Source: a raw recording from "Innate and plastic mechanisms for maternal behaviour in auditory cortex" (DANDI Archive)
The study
The authors imaged calcium in excitatory or inhibitory neurons of the auditory cortex of female mice while playing pure tones, pup distress calls and calls morphed in tempo. They ask how much of the cortex's sensitivity to pup calls is innate, and how co-housing with a mother and litter, and oxytocin, shape it.

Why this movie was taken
It is one of many recordings. NV41 was imaged at baseline and again after co-housing; this is baseline, a pup-naive virgin female (C57BL/6). Two-photon imaging in vivo of a calcium indicator (type not recorded) in inhibitory neurons; a cell brightens as calcium rises with firing. Prototypical calls (the most common interval between syllables) and non-prototypical calls were played; the session name suggests j8a (prototypical) and j1a and j3a (non-prototypical). Sound times are not stored. One grey panel, about 3.9 frames per second, 0 to 58.11 s, an excerpt (raw frames 799-1032 of 1220). A 7-frame running mean (1.8 s) and spatial smoothing blur fast changes; fine flickering grain is photon noise. Fixed contrast; no motion or bleaching correction. Scale not recorded; the view may be rotated or mirrored.

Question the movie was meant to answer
Do inhibitory neurons in a pup-naive female change in brightness during a session of pup calls, and if so which cells, when and by how much?

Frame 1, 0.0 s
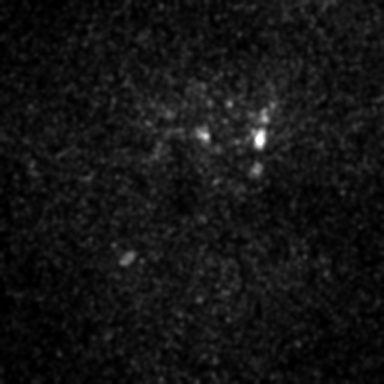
Inhibitory interneurons of the auditory cortex release GABA onto pyramidal cells and onto each other, setting how strongly, how selectively and when the local circuit answers sound. In mouse cortex generally they are a minority of neurons, driven by thalamic input and by nearby excitatory cells; subtypes such as parvalbumin, somatostatin and VIP cells act differently, and this movie does not separate them. When such a cell fires, calcium enters through voltage-gated channels and the indicator brightens, then fades as calcium is cleared. The experiment asks whether pup calls at typical or altered tempo engage these cells before the female has had any experience of pups.

At this moment only a few structures carry strong signal. One compact, probable cell body is by far the brightest, with smaller bright patches beside it that could be its own dendrite or neighbouring cells. A dimmer probable soma lies to one side, another close by, and an isolated oval one farther away. Faint threads nearby are probably neurites. The rest of the tissue is near-dark, so other labelled cells may be quiet, weakly labelled or out of focus. The excerpt opens mid-session, so this is not a guaranteed silent baseline, and one frame cannot tell recent firing from high resting fluorescence.

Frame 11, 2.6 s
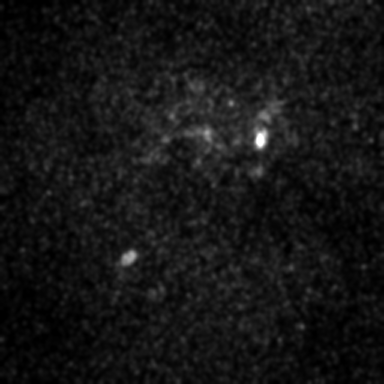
The labelled structures change in opposite directions, so the field shows no common rise in calcium, and part of the change is probably the tissue moving through the focal plane. The dimmer body beside the brightest cell fades by about a quarter over 2.6 s, and the small patch on the brightest cell's far side dims by a similar share or more. The isolated oval cell holds steady until about 1.3 s, then nearly doubles its signal by 2.6 s.

Taken alone, the fade fits calcium being pumped out after firing, and the oval's rise fits spiking that has just begun in that cell. But the oval's rise starts as the rest of the field changes form: the fading body gives way to a bent thread, the process beside the brightest cell changes outline, and the bright bodies shift slightly sideways. Calcium clearance would not do that; a small brain movement would. The structure I called a dimmer soma may therefore be partly a neurite. The brightest cell stays near the display ceiling, which could hide changes in its calcium.

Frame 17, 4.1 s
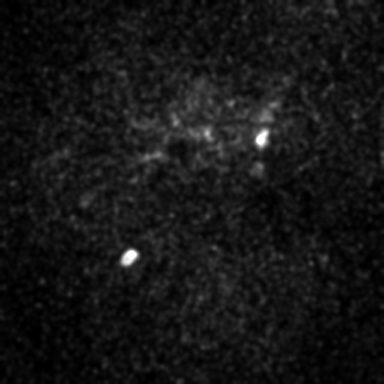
The isolated oval cell now raises its calcium strongly, most likely because it fires a burst of spikes. It climbs from mid-grey to near the display ceiling within about 0.7 s and stays there to 4.1 s, to at least three and a half times its level at the start, the ceiling hiding the true peak. The 1.8 s averaging stretches a sudden onset into a ramp, so the true rise may have been faster. The cell keeps nearly the same outline and place, and a soma usually changes brightness relatively little with a few micrometres of axial movement (PMC7318612), which favours calcium entry. Still, the rest of the field finishes changing form just before the oval peaks, so focus may add to the signal.

A faint round body on the oval cell's far side from the central patch brightens over the same period, clearest from about 3.6 to 4.1 s. It could be a second cell active with the oval one, or a cell entering focus. The brightest cell stays saturated, and its neighbouring patches change little. A thin probable neurite emerges beyond the bent thread from about 3.6 s, through calcium entry or drift into focus. Without sound times, this activity could be call-evoked or spontaneous.

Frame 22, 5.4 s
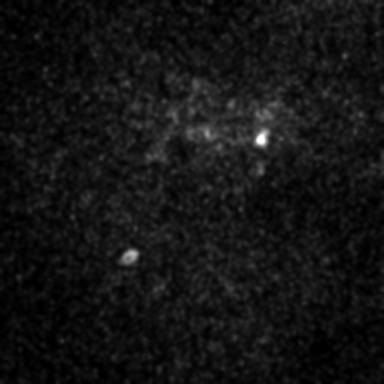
The oval cell is now recovering: its burst has probably ended or slowed, and pumps and exchangers are clearing calcium faster than new spikes bring it in. It stays near the display ceiling until about 4.4 s, then dims to mid-grey by 5.4 s, still nearly twice its level at the start. Its outline and place hold, and the central patches have not returned to their opening form, so a simple reversal of the earlier movement does not explain the fall. That strengthens the case for a calcium transient. The 1.8 s averaging could make a brief transient look like this plateau and ramp, so neither burst length nor clearance rate can be read directly.

As the cell dims, its centre appears darker than its rim, as expected if the indicator fills the cytoplasm but is largely kept out of the nucleus. This supports its being a cell body.

The brightest cell remains clipped at its core, but the core shrinks and its unclipped margin dims by about a tenth, so a fall in calcium or a change of focus there is possible. The faint round body dims too. The bent thread beside the dim central patches breaks up into faint haze, through falling calcium or slight focal drift.

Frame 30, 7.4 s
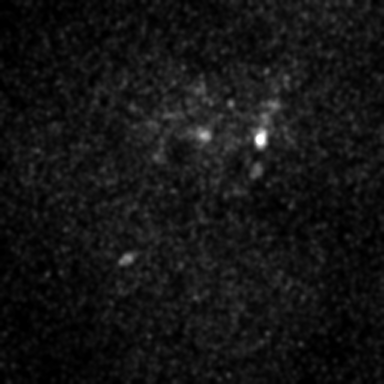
The tissue has probably shifted slightly through the focal plane, so this interval mixes focus change with calcium. Several structures change form together: the oval cell dims further, narrows and loses its dark centre by about 6.4 s, as if the plane now cuts nearer its edge. Meanwhile the patch just beyond the brightest cell grows from a faint smudge into a small oval, perhaps a separate soma, and the brightest cell elongates, with a beaded process clearer on its other side.

From about 6.7 s a compact spot also brightens among the dim central patches. Calcium entry there could produce this, but the spot and the small oval lie where two structures faded together early on, so their joint return favours the tissue moving back.

The oval cell comes close to its opening level by about 7 s. Its last dimming may be the tail of calcium clearance, but it overlaps this return of the tissue, so focus probably contributes here, more than it did to the steeper fall before. The brightest cell remains saturated, hiding its calcium.

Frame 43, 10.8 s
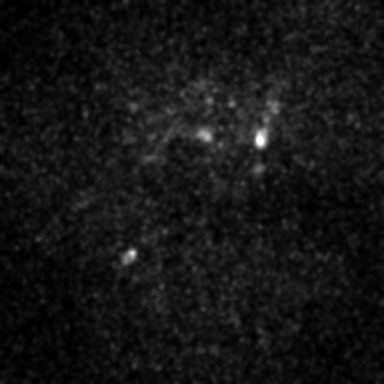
No labelled cell produces a clear burst here; the inhibitory neurons seem to hold fairly steady calcium while small tissue movements change which parts are in focus. The bent thread, lost in haze by 5.4 s, reappears from about 9.2 s and by 10.2 s runs almost continuously to the bright central spot. It is therefore probably a dendrite of a cell at that spot. The spot brightens by about a fifth as the thread returns, peaking near 10.0 s and falling back by 10.8 s. Firing that also fills the dendrite with calcium could do this, but the thread's return at nearly the same place fits refocusing at least as well.

The small oval beyond the brightest cell fades, partly recovers near 9.7 s, then shrinks, while the central spot persists. Their earlier joint changes therefore do not show that they always move or fire together.

The isolated oval cell brightens by about half from its low near 7.7 s, mostly at one end from about 9.7 s, as its outline steepens. A few spikes could contribute, but the uneven, shape-changing rise is weaker evidence for firing than its earlier transient. The brightest cell remains saturated.

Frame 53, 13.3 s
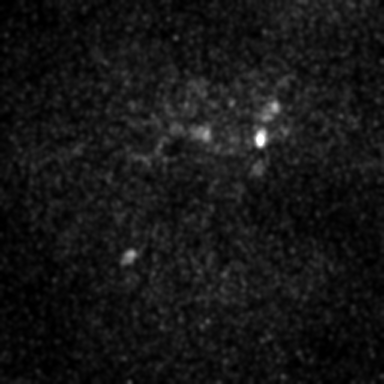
The inhibitory neurons again show no clear burst, and slow tissue movement probably still decides much of what is in focus. The isolated oval cell keeps most of its modest rise until about 11.8 s, then dims to mid-grey by about 12.3 s and holds. Calcium clearance after a few spikes would do this, but its brighter end also evens out, so focus may contribute.

The beaded process beside the brightest cell brightens and thickens from about 12.5 s into two blobs, now separated from that cell by a dark gap. Local calcium entry is possible, but the changed shape suggests a new depth, and the blobs may belong to another cell.

The central spot dims and spreads into a diffuse patch. The bent thread fades, then returns by 13.3 s along a more kinked path, skirting a dark rounded gap that could be an unlabelled soma or a capillary. This weakens my earlier claim that the thread is that spot's dendrite. The brightest cell stays saturated.

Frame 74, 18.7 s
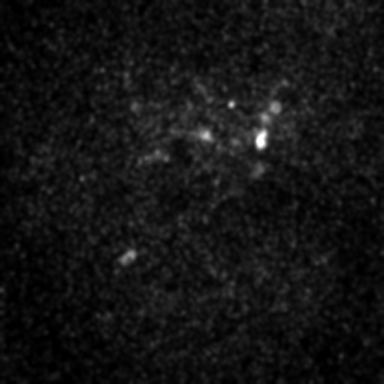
The inhibitory neurons still show no field-wide or clear somatic burst, and slow focal drift probably explains most of the change. The central patch condenses by about 15.9 s into a brighter spot with a tapering tail, as expected if a soma and the base of a dendrite come back into focus; some calcium entry could add to this. The bent thread breaks up, and only a short segment is visible by 17.9 s.

The brightest cell broadens from about 15.9 s and then elongates toward the two blobs, which become a rounder, beaded chain nearly touching it. The dark gap seen earlier has therefore largely closed, making a beaded dendrite of that cell plausible again, though separate cells remain possible.

A tiny fixed punctum between the central spot and the blobs flickers, then brightens clearly by 17.9–18.7 s. It could be a bouton or a dendrite in cross-section, gaining calcium or sharpening in focus. The isolated oval cell stays mid-grey while its outline lengthens, so it shows no new burst.

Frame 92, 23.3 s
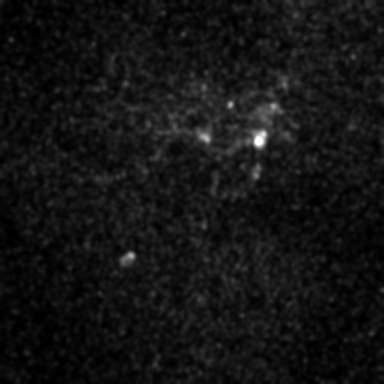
The inhibitory neurons show no clear burst here, and slow movement through the focal plane still best explains most changes. The beaded chain beside the brightest cell loses its separate blobs and becomes a diffuse patch by about 22.5 s. Falling calcium should dim the beads without merging them, so defocus is likelier. On that cell's opposite side, the faint patch condenses into a small oval by about 21.8 s, then narrows to a streak by 23.3 s, making a neurite at least as plausible as the separate soma I suggested.

The central spot dims from about 21 s and loses its compact form, while faint threads emerge around it by 23.3 s, including one toward the brightest cell. Calcium clearance may contribute, but this does not establish that the cells are connected.

The punctum keeps its place and dims only modestly, which fits a neurite running through depth, though a bouton remains possible. The isolated oval cell dims by about a third between 19.5 and 21.5 s as it narrows, then partly recovers and becomes more compact and brighter at one end, weak evidence for new spikes.

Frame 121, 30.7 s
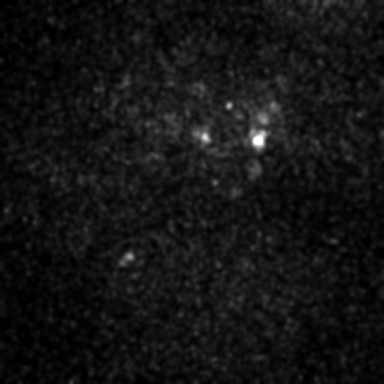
The inhibitory neurons again show no clear burst, and small shifts in depth probably explain most of the change. The isolated oval cell dims until about 27.4 s, recovers by about 28.9 s, then fades again by 29.7 s. Near 27 s the brightest cell's saturated core also shrinks and stretches before becoming compact again. A joint drop in firing is possible, but simultaneous dimming with changing outlines fits tissue movement better.

The diffuse patch beside the brightest cell resolves again into beads reaching toward it by 27.1 s, then its outer part fades, consistent with a beaded process crossing the focal plane. A thin curved thread between the brightest cell and the central spot reappears at 29.4 s near its earlier path, so it is probably a real neurite, though its parent cell is unknown.

On the brightest cell's opposite side, the streak rounds into a faint patch, and a second, ring-like patch persists beyond it from about 25.9 s. These could be dim somata with indicator-poor nuclei, which weakens my neurite reading. Another faint rounded patch shows between the brightest cell and the central spot from about 25.9 to 27.6 s only. The punctum gains over a third by about 26.5 s, falls to little more than half its peak by 28.7 s and then recovers. Calcium entry into a bouton is possible, but so small a structure also changes greatly with a few micrometres of focus (PMC7318612).

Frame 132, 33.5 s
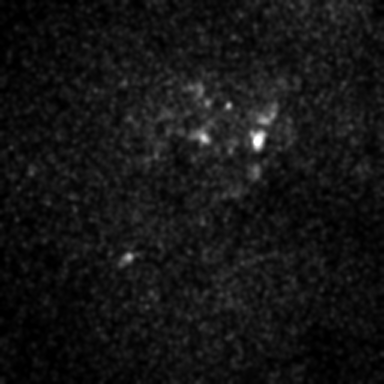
The inhibitory neurons still show no clear somatic burst. The gradual appearance and loss of fine structures fits a slow shift through depth better than a shared response to sound. A second punctum emerges between the central spot and the first punctum from about 32.3 s, while a hooked patch just beyond it strengthens by 33.5 s; the first punctum dims near 31.7 s and recovers by 33 s. Calcium entry into a local process could do this, but over the same period a small spot on the opposite side of the central spot disappears and the ring-like patch blurs, as expected if one layer replaces another.

The two blobs beside the brightest cell merge into a curved band by 33.5 s, which makes a continuous neurite more likely than two separate cells, though its parent remains uncertain. The brightest cell's saturated core lengthens by 32.3 s, so its calcium stays unreadable. The isolated oval cell changes little in brightness; a short, faint extension at one end from about 32.3 s may be the base of a dendrite.

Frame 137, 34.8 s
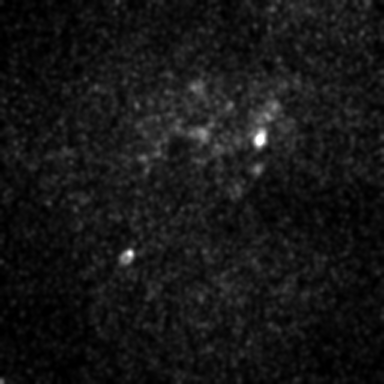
The isolated oval cell brightens again, but the tissue is moving at the same time, so new spiking is possible rather than established. The cell stays mid-grey until about 34.3 s, then brightens over the next half second, mostly at one end. It also becomes rounder and regains a darker centre, as expected if the plane again crosses its cytoplasm around an indicator-poor nucleus. Calcium entry could add to the rise, since refocusing alone need not make one end so bright.

The other structures support a movement that begins slightly before the cell brightens. From about 34.0 s the whole field slides sideways. The central spot fades into a diffuse patch, both puncta weaken, and the bent thread partly returns around the dark gap, much as at 13.3 s. The tissue has probably returned to a similar depth. The curved band beside the brightest cell becomes patchy, while the patch on that cell's opposite side condenses into a small oval. The brightest cell's core is more compact but still saturated, so its calcium remains unreadable.

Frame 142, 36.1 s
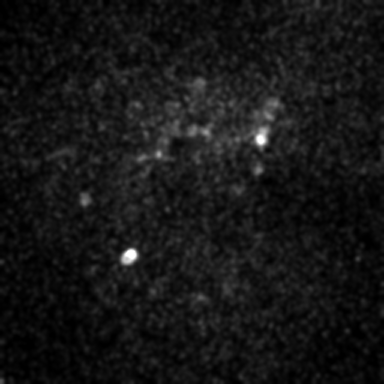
The isolated oval cell probably fires a second burst, and a second, dimmer cell may be active with it, as it may have been during the first. The oval cell's rise spreads from one end across most of its body, reaching the display ceiling by about 35.6 s and holding there to 36.1 s. Its outline and place within the tissue stay nearly constant, so calcium entry now looks more likely than at 34.8 s, when refocusing explained much of the change.

A small round body, probably a soma, stands out on the oval cell's far side from the central patch from about 35.1 s and peaks near 35.8 s, rising in step with the oval cell. It lies where a fainter round body accompanied the oval cell's first transient. Two joint rises could reflect shared input, including sound, but both come with tissue movement, 1.8 s averaging blurs their order and sound times are missing.

The field keeps sliding until about 35.8 s, in all by about a third of the oval cell's width. A faint thread appears beyond the bent thread by 35.8 s, and the bent thread gains a bright node, so depth is changing too and the round body could have come partly into focus. The brightest cell's core becomes smaller and rounder, so the rise is not field-wide.

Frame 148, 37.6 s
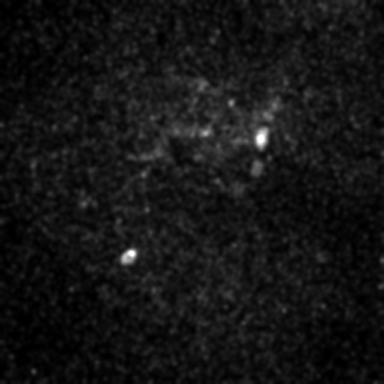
The isolated oval cell is probably past the peak of its second burst, with calcium now leaving faster than new spikes bring it in. It stays near the display ceiling until about 36.6 s, then dims gradually, first at one end, and a darker centre returns by 37.1–37.6 s. The cell keeps its outline and place, and this course resembles its first transient, which supports calcium clearance from cytoplasm around an indicator-poor nucleus. The central spot stays dim throughout, so the tissue has not simply moved back. The oval is still well above its earlier mid-grey, so recovery is incomplete.

The small round body fades alongside it, by more than half between 36.1 and 37.6 s, and is then only faint haze. A parallel fall keeps shared activity possible, but the body also loses its rounded form, so a brief pass through focus fits too.

Depth is indeed shifting: a fine curved neurite with a bright node appears below the bent thread from 36.9 s, as that thread's own node fades, and the punctum near the blobs returns by 37.1 s. The brightest cell's saturated core lengthens, leaving its calcium unreadable.

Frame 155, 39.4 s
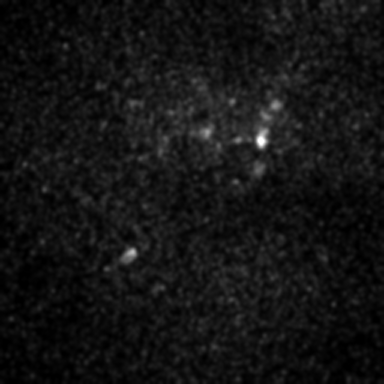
The isolated oval cell keeps recovering from its probable second burst, as pumps and exchangers clear calcium faster than new spikes bring it in. It dims steadily to mid-grey by 39.4 s, with one end staying brightest. From its peak the signal takes about 1.8 s to fall halfway, against about 1.0 s in the first transient. A larger calcium load or a few continuing spikes could slow it, but the clipped peaks and focal drift prevent a fair comparison. The dark centre fills in and the outline narrows late, so focus probably contributes to the dimming.

The tissue is still shifting in depth: the bent thread is lost by about 38.4 s, while the two blobs beside the brightest cell sharpen. A short neurite from that cell toward the central spot also gains a node by 39.2 s. The cell's saturated core shrinks toward one end, leaving a dimmer part that merges toward the blobs. Falling calcium is possible, but this uneven change fits refocusing better.

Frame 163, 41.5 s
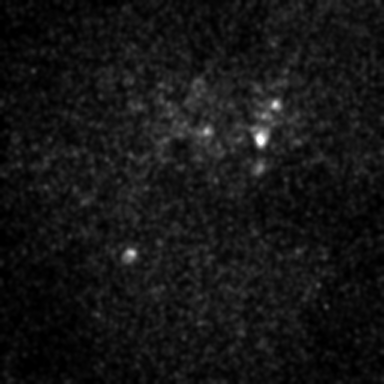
The oval cell has finished most of its recovery from the second burst, and no new clear burst follows. It dims to mid-grey by about 40.2 s, then becomes rounder and regains brightness at one end by 41.2–41.5 s. A few spikes could add calcium, but the changing outline again points to depth.

Between about 41.2 and 41.5 s the central spot condenses, the outer blob sharpens and the patch on the brightest cell's opposite side becomes more compact. Shared input could raise calcium in all of them, but over the interval the node on the short neurite, the punctum near the blobs and a small spot beyond the patch fade. Such a mixed gain and loss fits one layer replacing another. The dark rounded gap also reappears beside the central spot.

The brightest cell's dim part widens from about 40.4 s into a wedge facing the blobs, perhaps a soma with dendrites leaving its broad end. This reversal of its earlier shrinkage supports refocusing; its core remains saturated.

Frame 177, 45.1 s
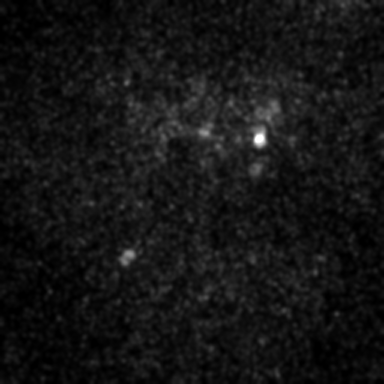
The inhibitory neurons show no clear burst here, and movement through depth still best explains most changes. The central spot brightens by about 42.8 s with a tail tapering away from the brightest cell, then fades after 43.8 s. Calcium entry could contribute, but the spot and tail look much as they did near 16 s, favouring a soma and proximal dendrite refocusing. The bent thread partly returns around the dark gap by 44.5–45.1 s as the spot fades.

The outer blob and inner beads join into a short rod by 42.8 s, then spread into a dim patch. That spreading points to defocus rather than calcium clearance alone. The brightest cell's wedge narrows by 42.8 s, so its broad end may have been an overlapping neurite rather than its soma; its core remains saturated. The patch on its opposite side becomes rounder.

The oval cell stays brightest at one end until about 43.3 s, then dims and lengthens into two lobes. Some calcium clearance is possible, but the changed form implicates focus.

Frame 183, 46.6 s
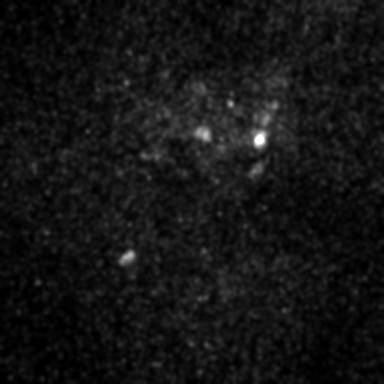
The inhibitory neurons show no burst that can be separated from movement, and another layer of tissue has probably come into focus. The central spot condenses and brightens from about 45.8 s while the bent thread disappears around the dark gap, leaving a short segment at its far end. Calcium entry into a soma could add to the spot's rise, but the same exchange between spot and thread has occurred before, in both directions, which favours refocusing. The punctum near the blobs also returns to its usual place from 45.6 s.

Beside the brightest cell, the dim patch looks faintly ring-like at about 45.8–46.1 s, then narrows into a beaded chain by 46.6 s. A dim soma may therefore lie next to, or overlap, the neurite. The patch on that cell's opposite side stretches into an oblique streak with a thin extension, so a neurite or a soma with a dendrite now fits better than a rounded soma alone.

The isolated oval cell's two lobes merge with only slight brightening, weak evidence for spikes. The brightest cell stays saturated.

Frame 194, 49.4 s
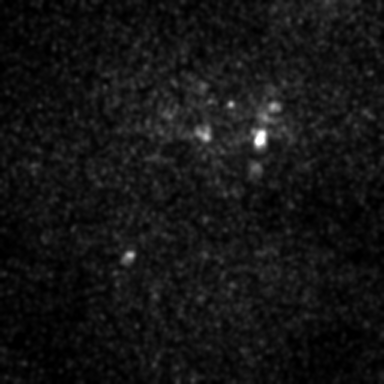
The inhibitory neurons show no clear burst over these 2.8 s, and a gradual depth shift best explains most of the change. The central spot does rise briefly, by about a third from 46.6 s to a peak near 47.6 s, then falls back to its starting level by 49.2 s. A few spikes followed by clearance would give this course, but the spot also becomes brightest at one edge and then looks notched, so a change of focus is at least as likely.

The beaded chain beside the brightest cell separates from about 48.1 s into a strengthening outer blob and a dimmer inner bead. Local calcium entry could brighten the blob, but on the cell's opposite side the oblique streak loses its extension and rounds into a dim patch by 49.4 s. That return to a rounded form favours a soma with a dendrite that passes in and out of focus over a neurite alone.

The isolated oval cell shortens into a compact body, brightest at one end, so focus probably changes there too. The punctum strengthens by roughly a third and keeps its place, as a bouton or thin neurite would on entering focus. The brightest cell's core lengthens but remains saturated, leaving its calcium unreadable.

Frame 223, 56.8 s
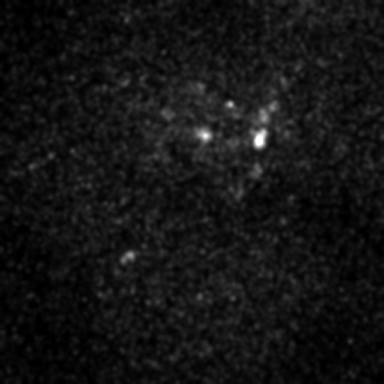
The inhibitory neurons again show no clear burst over these 7 s, and the tissue keeps drifting slowly through the focal plane. The central spot splits into two lobes by 53.2 s, fades by 54.3 s, then condenses and brightens to 56.8 s with a short tail. Spiking could add to this late rise, but the spot has regained this form several times before, so a refocused soma and dendrite base is likelier.

Beside the brightest cell, the outer blob peaks near 52.0 s, when fainter beads extend beyond it in line with the chain. It then fades while the inner bead strengthens. This alignment favours one beaded neurite crossing the plane over separate cells, and the exchange between beads fits a change in depth, though local calcium entry is possible.

The punctum changes most: it weakens by 52.0 s, nearly doubles by 52.5 s, halves by 54.3 s and doubles again by 56.3 s. Repeated calcium entry into a bouton could do this, but so could small movements of a structure this size. The isolated oval cell dims and alternates between two-lobed and compact forms, without repeating either earlier transient. The brightest cell remains saturated, so its calcium stays unreadable.

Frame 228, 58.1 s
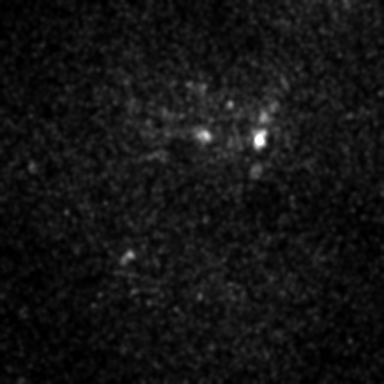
The inhibitory neurons end the excerpt without another clear burst, and a slight depth shift again explains the changes best. On the brightest cell's far side, the faint patch fills into a smooth oval by about 57.6 s while the V-shaped thread near it fades. The rounded form strengthens the case for a dim soma, and the opposite changes in the two structures favour refocusing over calcium entry.

The central spot dims slightly and broadens as a short segment of the bent thread returns across the dark gap, the same exchange seen before. Some calcium clearance is possible, but the late rise at 56.8 s now looks even less like a burst. The punctum also weakens, by about a third.

The isolated oval cell stays dim, brightest at one end. Its two transients, near 4 s and 36 s, remain the clearest probable bursts here; the small round body brightened with it both times, but is faint now. Without sound times they cannot be tied to pup calls, and the saturated brightest cell could hide its own responses.

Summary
Inhibitory neurons in auditory cortex release GABA, which controls how strongly and when nearby neurons answer sound. Firing admits calcium and brightens the indicator; pumps and exchangers then remove the calcium and the signal fades.

In this pup-naive female, one isolated oval cell produced two probable calcium transients. The first began about 1.5 s, passed half its height near 2.8 s, peaked near 4 s and was back near its starting level by about 7 s. The second began about 34.5 s, passed half its height near 35.1 s, held the display ceiling from 35.6 to 36.6 s, and faded to mid-grey by about 39.4 s. A dim round body brightened with it both times, faintly at about 3–5 s and clearly at about 35–37 s. No other labelled structure showed a convincing burst. The brightest cell's core stayed saturated, so its calcium was unreadable.

Most remaining change came from tissue moving through the focal plane. The central spot, bent thread and beaded neurite repeatedly appeared, blurred and returned in similar forms. At 0, 10.8 and 58.1 s the main bodies hold nearly the same places, so this drift is partly reversible.

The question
The movie answers it partly. At least one inhibitory neuron probably changes its calcium during the session: the isolated oval cell, at about 1.5–7 s and 34.5–39.4 s. Above its local surround it rises at least three- to fourfold; this is a lower limit for the brightness change because the peaks are clipped, but not a clean measure of calcium because focus may add to it. Both rises come as the whole field changes form, and the two peaks share the same field state better than either shares it with any other time. The first fall is the best evidence for calcium: the cell loses about two thirds of its rise by 5.4 s while the rest of the field stays nearly as it was at the peak. The second rise coincides with the sharpest sideways slide of the excerpt, so it is the more confounded. Compare the frames at 4.1 and 5.4 s for the first, and 33.5, 36.1 and 39.4 s for the second. No field-wide response appears. Without sound times, neither event can be called pup-call-evoked, and the movie cannot compare call tempos. Dim or saturated cells could hide responses.

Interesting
1. In both events the field's change of form led the oval cell's rise by about half a second. Body movement or arousal might drive the cell while also moving the brain, or focus might create part of the signal. In mouse auditory cortex, running raises some somatostatin and other neurons and lowers others (PMC10216262). Somata usually change relatively little with a few micrometres of axial movement (PMC7318612), so focus alone is less likely. Confidence is low with two events. Recording running, pupil size and a calcium-insensitive label would separate these.

2. The small round body and the oval cell reach half-height together in both events. They may share input, or both may enter focus together. The first rise of the round body is faint, so confidence is low. Faster, motion-corrected imaging of both cells over many events, with sound times, would test it.

3. The second transient took about 1.8 s to fall halfway from its peak, against about 1.0 s for the first. A larger calcium load or continued spiking could prolong it, but clipping, averaging and drift make this weak evidence. Unclipped, faster imaging with simultaneous cell-attached recording would test it.

4. The bent thread repeatedly skirts a dark rounded gap beside the central spot, seen again at 41.5 s. An inhibitory neurite may run around an unlabelled, perhaps excitatory, soma, or along a capillary. The gap is moderately convincing; its identity is unknown. A depth stack with a vessel dye and a second neuronal label would identify it, and electron microscopy could show any synapses.

